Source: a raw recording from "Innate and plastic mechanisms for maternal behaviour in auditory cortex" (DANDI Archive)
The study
Mouse pups away from the nest emit ultrasonic distress calls, and virgin females can learn to retrieve them while co-housed with a mother and litter. The authors imaged calcium in excitatory or inhibitory neurons of the auditory cortex of female mice during pure tones, recorded pup calls, and calls morphed to be faster or slower.

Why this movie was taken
It is one of many raw recordings made to compare cortical responses to calls across stages of co-housing. NV36 is a C57BL/6 virgin, tested for retrieval every 12 h, here when she had just begun to retrieve. Two-photon imaging in vivo of excitatory neurons; a cell brightens as calcium rises with firing. The indicator is not named. Pup calls morphed in tempo (changed interval between syllables) were played; sound times are not stored. The file name includes 61f, listed as a prototype call, and numbers that may be morph settings (unsure). One grey panel, 232 frames, about 0.26 s apart, 59.14 s, cut from a longer recording (raw frames 401-634 of 2020). Running mean of 3 frames (0.8 s), slight smoothing, fixed contrast, gamma 0.85. No motion or bleaching correction; the authors note mirror alignment problems. Scale and orientation unknown. It may be uneventful.

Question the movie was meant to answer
Do excitatory neurons in auditory cortex respond to pup calls of different tempo at this stage, and which ones?

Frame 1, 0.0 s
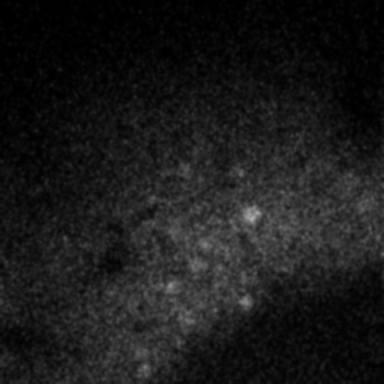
These are excitatory neurons in the auditory cortex of a virgin female who has just begun to retrieve pups. Their cell bodies sit in a mesh of dendrites and axons, the neuropil, which carries much of the diffuse indicator signal. Sound normally reaches such cells through the thalamus and neighbouring cortical cells, while local inhibitory neurons restrict when and how strongly they fire. Spikes open voltage-gated calcium channels; calcium enters within milliseconds, but binding and clearance stretch the indicator signal to roughly a second, so a brightening reports a burst rather than single syllables. Morphing the interval between syllables asks whether these cells prefer the natural tempo of calls or tolerate a range.

At the start the population looks mostly quiet: one soma clearly outshines the rest, a handful of others are only a little above the neuropil, and most cells cannot be told apart from it. The bright cell may be firing, or may simply hold more indicator or resting calcium; only a later rise or fall can decide. Dark gaps within the neuropil are probably blood vessels, which lack indicator. The dark margins cannot be read as silent cortex, since uneven illumination or misalignment could hide cells there.

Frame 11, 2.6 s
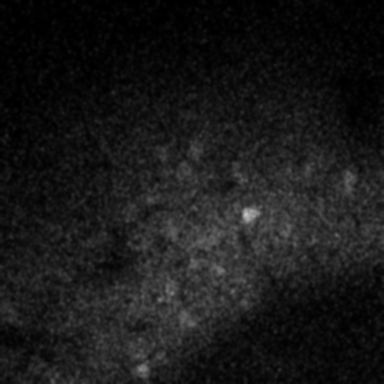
The brightest neuron fired a burst, which settles the earlier question: its calcium climbs within about half a second, peaks near 1.0 s, then falls with a time constant of about 2 s, so it is still clearing at 2.6 s. The fast rise and slower fall fit calcium entering during spikes, then being pumped out of the cytosol and released by the indicator. Its raised starting level could be the tail of earlier firing or simply more indicator.

Two other neurons, far from it on opposite sides, brighten slightly later and peak around 1.3 s. One has nearly faded by 2.6 s, while the other, at the edge of the lit tissue, remains faintly visible. A third cell, at the far lower end of the dark margin, brightens later still and is strongest near 2.5 s. The staggered timing could reflect different latencies to a call or unrelated spontaneous firing; without sound times neither can be chosen. A soma near the dark margin dims steadily, through falling calcium or a small focus shift. Most of the population shows no clear response, so activity here is sparse.

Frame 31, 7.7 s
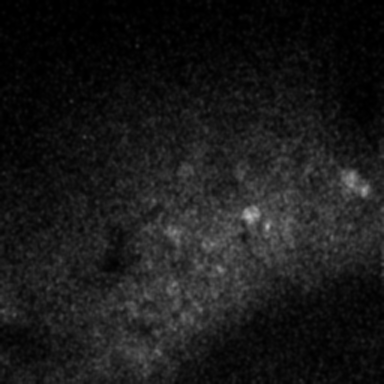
The brightest neuron fires again: its calcium falls to a low near 5.1 s, jumps by 5.9 s, then declines through 6.9 and 7.7 s. This second burst comes roughly 5 s after the first and has the same fast rise and slower decay. The low at 5.1 s is still above the neuropil, so part of its standing brightness is probably resting calcium or more indicator.

A neuron toward the edge of the lit tissue, faint at 2.6 s, fades, returns by 5.9 s and keeps climbing to 7.7 s, when a smaller body touching it also lights up. Its later peak could reflect a longer latency, or prolonged firing after a shared input. The repeat would fit successive calls, but two events cannot exclude spontaneous firing.

A spot much smaller than a soma appears beside the brightest neuron at 4.4–5.1 s, vanishes, then returns by 7.7 s. It may be an active dendrite, or a structure drifting through focus. Most cells remain quiet.

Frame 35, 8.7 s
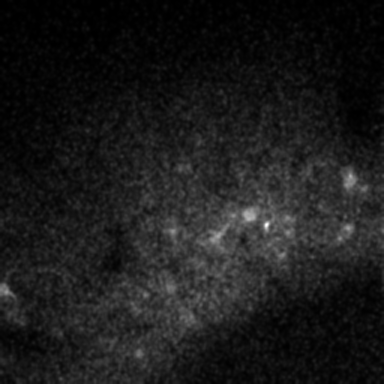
Dendrites and small cells around the brightest neuron light up together, either because local activity raised their calcium or because the tissue moved slightly in depth. From 8.2 s a straight, dendrite-like process sharpens near the brightest neuron, a bright body with a fine curved fibre appears at the opposite edge of the tissue, and several small spots emerge elsewhere. The neuropil between them brightens by roughly 15%, most strongly around the brightest neuron, as calcium in many fine processes would. The large vessel gap keeps its outline, while one smaller vessel blurs briefly near 8.2 s, so a small movement probably contributes, but a new layer is not needed. In visual cortex, calcium signals often spread through whole branches of a pyramidal cell's dendrites [PMC6974354], so thin processes appearing at once need not mean displacement.

The small body touching the edge neuron fades within about a second. The brightest soma keeps falling smoothly while the spot beside it rises to a peak at 8.7 s. The two do not change together, so that soma's dip and rebound at 5–6 s still reads as a second burst.

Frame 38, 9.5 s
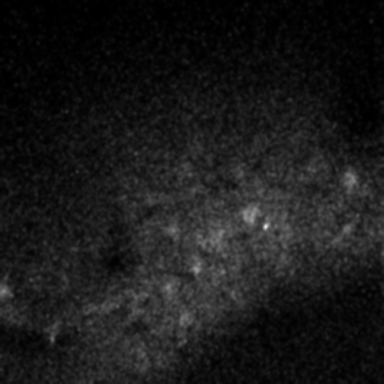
The structures that lit up at 8.2 s are losing calcium at different rates, while another neuron starts to fire. The straight dendrite-like process beside the brightest neuron loses more than half of its excess signal by 9.2 s, whereas the body at the far edge fades more slowly after its peak near 9.0 s and is still clear at 9.5 s. A single move of the focal plane would more easily remove both together, so clearance from separate processes explains this at least as well; a small displacement may add to it.

The brightest soma dims further and by 9.5 s looks broader, with a darker interior, as expected where indicator is kept out of the nucleus. The small spot beside it fades from its 8.7 s peak but remains distinct, as a small active dendrite might.

A soma between the vessel gap and the dark margin emerges abruptly from about 9.2 s and is bright by 9.5 s. Its rise within half a second, as neighbouring structures dim, favours a burst over a change of focus.

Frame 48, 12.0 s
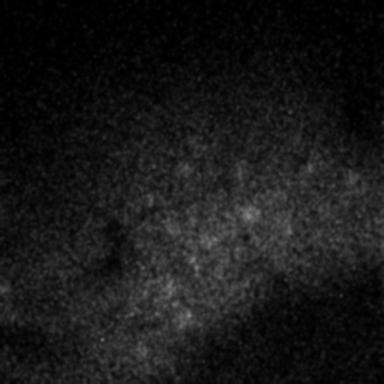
Calcium is clearing from the cells and processes that lit up around 8–10 s, and no new strong burst follows. The soma that emerged at 9.5 s peaks near 9.7 s and then dims. The edge neuron fades into the neuropil over about 2 s, the small spot beside the brightest neuron falls to a faint trace by about 10.0 s, and the brightest soma weakens to less than twice the neuropil level by 12.0 s. These falls start at different times and run for seconds, as clearance after separate bursts would.

The blood vessels argue against a lasting change of layer, because their shape does not depend on neuronal calcium. The large dark gap and the thin vessel running from it stay in place, and the small round vessel beside the brightest neuron, clear at 11.5–12.0 s, was already visible near 5 and 7 s. Small movements can still alter how sharply these profiles show in any moment.

The neuropil dims together with the cells, so the local surge of activity has probably ended. With no sound times, this quieter spell cannot be read as a gap between calls.

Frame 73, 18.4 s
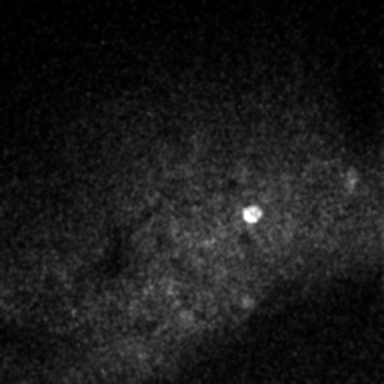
The brightest neuron has just fired a strong burst, the clearest event so far. Its soma falls to its lowest level near 13.8 s, gives a small, brief burst at 14.3–15 s, then sits low again until 17.9 s. By 18.4 s it far outshines every other cell, and parts are too bright for the display. The neuropil and large vessel gap hold nearly steady, so a focus shift cannot account for this rise. Its darker interior fits indicator kept mostly out of the nucleus. The low level beforehand weakens my suggestion that this cell simply holds more indicator or resting calcium.

A neuron beside the dark margin rises from about 14.5 s, just as the small burst occurs, peaks near 15.9 s and fades while its neighbours stay similar, so it probably fired too. It is fading as the brightest neuron ignites, whereas the edge neuron brightens together with that burst, as it did soon after the first one. A shared input could recruit these two, but chance overlap remains possible and call responses are unproven.

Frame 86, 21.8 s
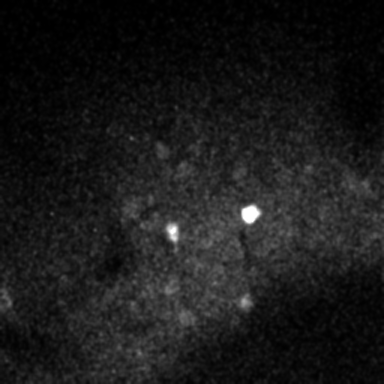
The brightest neuron reaches its calcium peak by about 20 s and then begins to clear it. Its soma stays too bright for the display from 18.9 to 21.8 s, but its unclipped rim climbs only until 19.5–20 s and then falls, as the clipped area also shrinks. The strong firing therefore probably lasted about 2 s, and the long bright spell is partly the display limit rather than continued spiking.

Other neurons follow different time courses. The cell across the tissue that lit up just after the first burst appears again by 18.9 s, peaks near 19.2 s and fades, trailing the brightest neuron by about half a second both times. The edge neuron dims by 20.0 s, and the small spot beside the brightest soma flashes at 19.2 s. Between the vessel gap and the brightest neuron, a body with a short process lights up abruptly by 21.8 s, probably from a burst, and the margin cell rises again from about 20.5 s.

A narrow dark streak, likely a capillary, lengthens beside the brightest neuron from 20.7 s, so a small movement may contribute to some faint somata at 21.8 s. None of this can yet be tied to calls.

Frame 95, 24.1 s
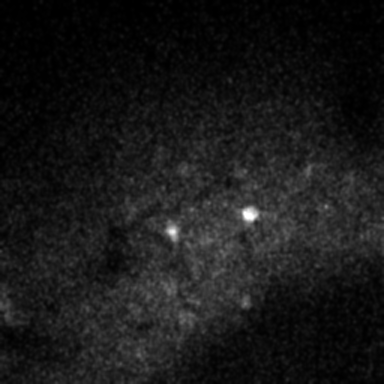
Calcium is falling in the two most active neurons, as pumps clear what entered. The brightest soma was already declining by about 20.5 s; its rim continues to fall with a time constant of 2.6 s, and internal shading returns from 23.3 s as the centre leaves clipping. Its upper part drops out first, which could be the nuclear region or a slightly different slice of the cell.

The tapered neuron near the vessel gap peaks near 22.3 s, when its body and thin process are clearest, then falls with a very similar time constant. This shape suits a pyramidal cell with a dendrite. The shared rate probably reflects calcium clearance and indicator kinetics rather than a shared end of drive, because the brightest neuron started to fall about 2 s before the tapered neuron peaked.

The margin cell also peaks near 22.3 s and fades, while the capillary streak breaks up near 23 s, so a small movement accompanies these changes. It need not govern them, since the bright cells keep falling smoothly.

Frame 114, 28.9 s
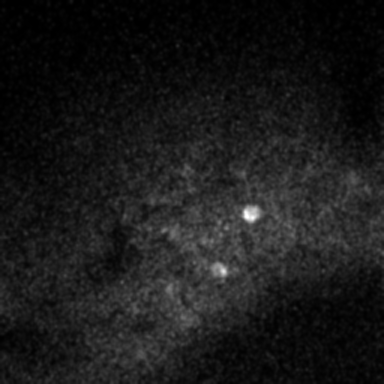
Two excitatory neurons have just fired within half a second of each other. A soma between the brightest neuron and the dark margin, inconspicuous until now, starts to rise at about 28.4 s. The brightest neuron, which had fallen gradually from 24.1 to 28.2 s, rebounds from about 28.7 s. The partner therefore probably leads by roughly 0.3–0.5 s, though temporal averaging limits that estimate. The vessel gap and neuropil change little and most somata do not brighten with them, so firing explains this better than displacement, although the tissue does jog slightly sideways at that moment. A shared input with different latencies could recruit both, but coincidence remains possible.

The brightest neuron's fall follows a time constant of nearly 3 s, close to that of its earlier bursts. Its long return therefore needs a larger starting load, not slower clearance or firing that tapered off. Its upper part is again dimmer than its lower rim, which favours an off-centre nucleus.

The neuron near the vessel gap fades mostly by 26.6 s and does not join the new event. A soma between these two brightens weakly near 25.3 s and more clearly near 26.9 s, probably firing separately.

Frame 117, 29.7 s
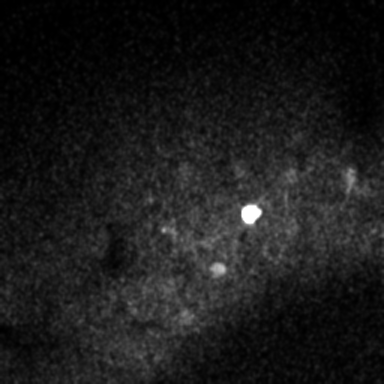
The brightest neuron keeps firing into a second large calcium load, while its partner's response levels off. Its soma is already largely clipped by 29.2 s and stays so through 29.7 s, hiding the peak. The soma nearer the dark margin barely gains, and its bright side patch evens out, either because calcium spreads through the cell or because the slice changes. The two cells therefore share an onset to within half a second but not a drive of equal strength or duration.

The edge neuron joins them, rising from about 28.9 s to a modest peak by 29.4 s with a thin fibre, as it has alongside several of the brightest neuron's earlier bursts. A straight process also appears near the brightest neuron from 29.4 s, but on the opposite side from the one at 8.2 s, and the body that lit up at the other end of the tissue then stays dark. This is a different set of structures, not the same layer returning. A faint process now leaves the brightest soma, probably a dendrite revealed by its calcium. A dim ring nearby resembles a quiet cell with a dark nucleus.

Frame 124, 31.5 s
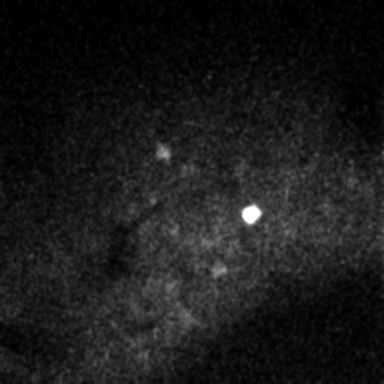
The brightest neuron holds its large calcium load until about 31 s and then starts to clear it, while its partner is already clearing. The brightest soma stays clipped throughout, but its unclipped rim is nearly level from 29.7 to 31.0 s and falls by 31.5 s, so firing probably continued for about 2 s after onset. The cell nearer the dark margin fades steadily with a time constant of about 3 s, as clearance after a shorter burst would.

The dendrite-like process on the brightest soma is clearest at 30.0–30.2 s and gone by 30.7 s, and the dim ring fades with it. The straight process nearby remains faintly visible to 31.5 s, so one shift of focus does not explain all of these. Faster clearance from a thin dendrite or a small movement could each hide the first process. The edge neuron fades too.

The cell across the tissue emerges at 31.0 s and brightens through 31.5 s. It lit up after the brightest neuron's first burst and again near 19 s, so it probably fired, this time about 2 s after the larger cell's onset.

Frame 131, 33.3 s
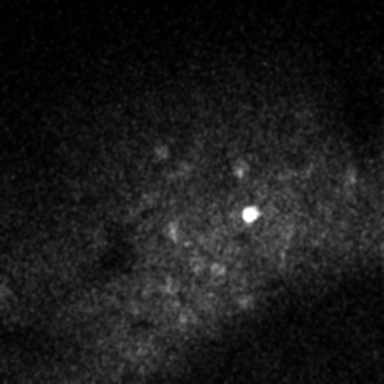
Several neurons rise in quick succession from about 32 s, which fits separate bursts close in time better than one shift of the tissue. The edge neuron starts first, near 32.0 s, followed by a cell on the other side of the brightest neuron from the dark margin at about 32.5 s, the tapered neuron near 33.0 s and the margin cell at about 33.3 s. One depth change should reveal them together, and the vessels keep their positions. The vessel gap's outline softens slightly, so small movements may still add to some of these rises.

The cell across the tissue peaks at about 31.7 s and fades before most of these appear, with a time constant near 2 s. Its brief rise and fall favours a small burst.

The brightest neuron is clearing its second large load. Its rim falls to about half of its peak by 33 s, the saturated area shrinks, and a short side stub shows by 33.3 s. Its partner nearer the margin becomes ring-like, as a cell with a dark nucleus would, and briefly stops fading.

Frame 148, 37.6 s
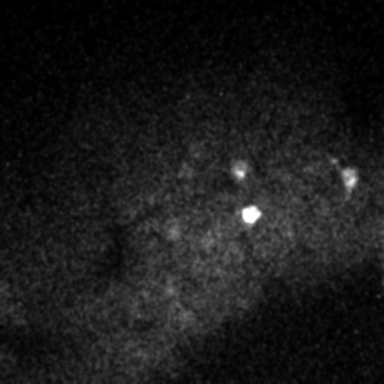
Three excitatory neurons fired within about a second and a half of each other. The brightest neuron's calcium declines until about 35.6 s, when shading is visible inside its soma, climbs from 36.1 s and is clipped again by 37.6 s. The cell on its far side from the dark margin starts to rise at about 36.4 s, then steps up more strongly from 37.4 s. The edge neuron lights up abruptly from 37.1 s, with thin processes showing. The late step in two cells suggests a common input, although chance overlap is possible. The rest of the population stays dim, which favours firing. This is the same edge neuron that brightened at 1.3, 8 and 29 s, now far more strongly, so its processes probably show because its own calcium is high.

Other cells follow different courses: the tapered neuron near the vessel gap peaks around 34.1 s, and the margin cell stays raised until 35.3 s and then fades. This supports separate bursts for the group seen at 33.3 s.

The brightest neuron's strong rises begin near 18.0, 28.7 and 36.1 s, so their spacing is uneven, about 10.7 and 7.4 s, with smaller bursts at other times. That gives little sign of regular pacing.

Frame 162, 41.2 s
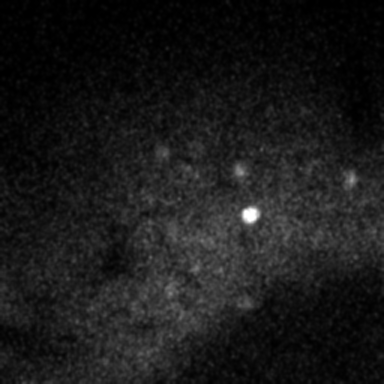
The three neurons that fired together are now clearing calcium at similar rates. The edge neuron and the cell on the brightest neuron's far side from the dark margin peak by about 38.1 s and fade gradually to 41.2 s, with time constants of 2.5–3 s. The brightest soma is clipped at its centre, but its rim peaks near 38.1 s and falls steadily from about 39 s, so its firing ended at nearly the same time as theirs.

The edge neuron's upper process loses about three quarters of its excess signal by 39.4 s, when its soma has lost about half. Small dendrites can clear calcium faster than somata, but a slight depth shift would do the same. The soma's slow fade strengthens the case that it fired.

The margin cell brightens again from 39.2 s and weakens after 39.7 s, a probable small burst after the others peaked. The cell across the tissue emerges once more at 41.2 s, weakly, and firing is the simpler reading given its earlier bursts. The staggered recruitment remains untied to calls.

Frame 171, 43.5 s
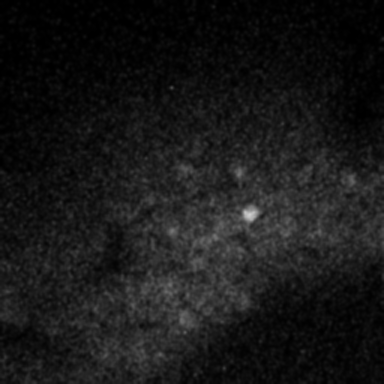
The brightest neuron is clearing its calcium with no sign of a new burst. Its soma leaves clipping between 41.5 and 42.8 s and keeps dimming to 43.5 s, when its upper part is again darker than the lower rim. That pattern has now returned after several large loads, which strengthens the case for an off-centre nucleus. The edge neuron and the cell on its far side from the dark margin fade from much lower levels. All three fall with time constants near 3 s, so the differences in brightness mainly reflect how much calcium each took on.

A few weak, brief signals pass through other cells. The cell across the tissue that emerged at 41.2 s is gone by 42.5 s, and the margin cell gives another small rise near 41.7 s, then fades. The tapered neuron between the vessel gap and the brightest neuron is weakly raised from 42.0 s and dimmer by 43.5 s. Small bursts would fit these changes. The dark streak beside the brightest soma shows here much as it does at other times, so there is no clear sign of a depth shift.

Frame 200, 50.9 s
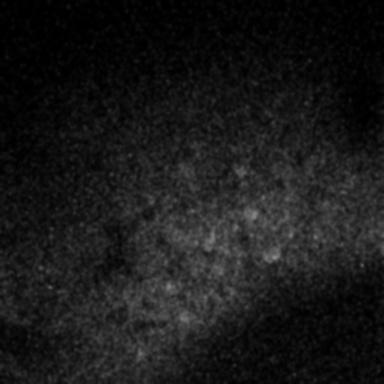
The brightest neuron has gone quiet and cleared nearly all its calcium. Its soma keeps dimming, with at most a faint rebound near 47 s, until by 49.7 s it is close to the lowest level seen so far. The whole fall from 42.5 s follows one time constant of about 3 s, close to its earlier decays, so clearance of a large load is enough to explain the long tail without continued firing. This low level again argues against high resting calcium. No strong burst appears near 46–47 s, which is further evidence against regular pacing.

The edge neuron also fades into the neuropil by about 48 s. A soma between the brightest neuron and the dark margin, faint at 49.7 s, is distinct by 50.9 s. It is not the partner from 28.9 s, which lies nearer the vessel gap and stays dim. Its rise is slow and weak, and a tapered body and the round vessel sharpen nearby at the same time, so a small movement could reveal it as readily as firing.

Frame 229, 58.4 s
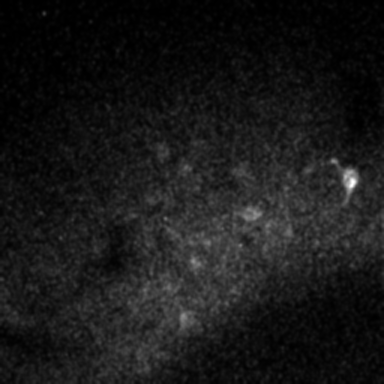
Excitatory neurons are firing one after another, mostly in turn. The soma that first emerged at 9.5 s, between the vessel gap and the dark margin, lights up by 52.2 s with a long process, probably a dendrite; the tapered neuron nearer the gap stays dim. Its calcium then falls with a time constant of about 3 s, but by 54.8 s the process has lost about 60% of its excess signal and the soma only about 30%. Calcium clears faster from thin processes, which have more membrane per volume, though a small movement could also hide it.

A second soma at the margin, well apart from the margin cell active earlier, fires at about 53.8 s and again at 55.3 s, with a thin process of its own. The brightest neuron and the cell across the tissue then rise nearly together at 56.5 s, peak by 57.1 s and are weaker by 58.4 s, so this load is smaller and shorter than the large ones. The same two overlapped near 1 and 19 s.

The edge neuron then flares by 58.4 s with two processes, as it did more weakly near 37.6 s. The sequence could reflect different inputs or spontaneous activity; without sound times, tempo preference remains unresolved.

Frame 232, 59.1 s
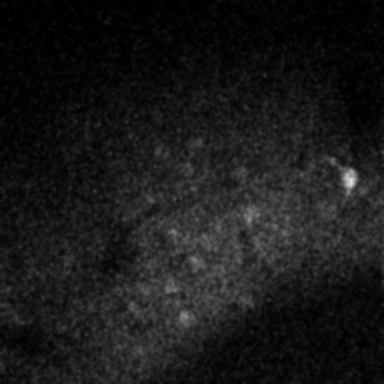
The edge neuron still carries a high calcium load from its recent burst and is only beginning to clear it. Its soma peaks near 58.6 s, stays bright through 58.9 s and dims slightly by 59.1 s, as its lower process shortens and the bead on its upper process fades. Faster clearance from thin dendrites would fit, as seen after its burst near 37.6 s, although a small movement cannot be excluded over so few frames.

The brightest neuron's ring breaks up into a weak, irregular patch by 59.1 s, so its calcium is probably still falling, although a changed slice would also disrupt the ring. The second soma at the margin, active near 54–56 s, stays faintly raised without a new burst.

The recording therefore ends with sparse activity: a few excitatory neurons fire repeatedly, mostly in turn, although the edge neuron and the cell across the tissue have risen near several of the brightest neuron's bursts. Whether any of them follows call tempo cannot be judged without sound times and repeated trials.

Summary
Excitatory neurons in auditory cortex integrate thalamic and local input while inhibitory neurons limit their firing. Spikes admit calcium within milliseconds, but clearance and indicator kinetics stretch each burst to a second or more. Here activity was sparse and dominated by one neuron. It fired brief bursts near 1, 6 and 14.5 s, large ones from about 18.0, 28.7 and 36.1 s, and a smaller one near 57 s, and was nearly quiet by 49.7 s. The large loads took many seconds to disappear, but they fell with time constants of 2.5–3 s, little slower than the first burst, so each probably reflects only about 2 s of strong firing. The edge neuron rose with several of these bursts, and a cell across the tissue followed some of them; other cells fired in turn. The 52 s burst came from the soma first seen at 9.5 s, and the 54–56 s bursts from a second cell at the margin. Vessels and resting cells stay in place throughout, so the plane was broadly stable, with small movements, most noticeable near 8 and 22 s, that leave weak changes uncertain.

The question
The movie does not answer the question. It shows that a few excitatory neurons are active at this stage: the brightest neuron, its partner at 28.4 s, the edge neuron (most strongly at 37.6 and 58.4 s), the cell across the tissue, the tapered neuron and two cells at the margin. Without sound times, none of these events can be assigned to a call, still less to a tempo. The large bursts are unevenly spaced (10.7 and 7.4 s), with smaller ones between, so there is no clear pacing. In other work, responses of auditory cortex to played-back pup calls grew during co-housing up to retrieval onset [PMC8387235], so call responses are plausible here but not shown. Sparse activity is also usual: in awake rats, sounds strongly drive fewer than 5% of auditory cortical neurons at any instant [PMC2214813]. Quiet cells cannot be called unresponsive, because dim margins and small movements could hide weak signals. Aligning repeated trials to each morph is needed.

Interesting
1. Bursts tended to begin when the tissue jogged slightly sideways, by about a pixel, more than shifted timings would predict. Brief body twitches, spontaneous or sound-evoked, accompany activity in some auditory cortical neurons [PMC13326863], so movement, arousal or sound could each be the cause. Confidence is low, because a second recording from the same session did not show it and depth motion could add to it. Recording whiskers, pupil and sound times would test it.

2. The edge neuron and the cell across the tissue rose near several of the brightest neuron's bursts, the latter usually about half a second later, while others joined once. Some shared input is possible, with low to moderate confidence; in another recording from the session the cell across the tissue was again weakly related to it, but the edge neuron was not clearly so. Correlations across the full recordings, compared with time-shuffled data, would test it.

3. Thin processes lost signal faster than their somata: about 60% against 30% by 54.8 s in the soma that fired at 52 s, and likewise in the edge neuron after 38 s. Faster dendritic clearance is plausible, with moderate confidence, because small displacements would look similar. Fast volume imaging with a calcium-independent structural marker would distinguish them.

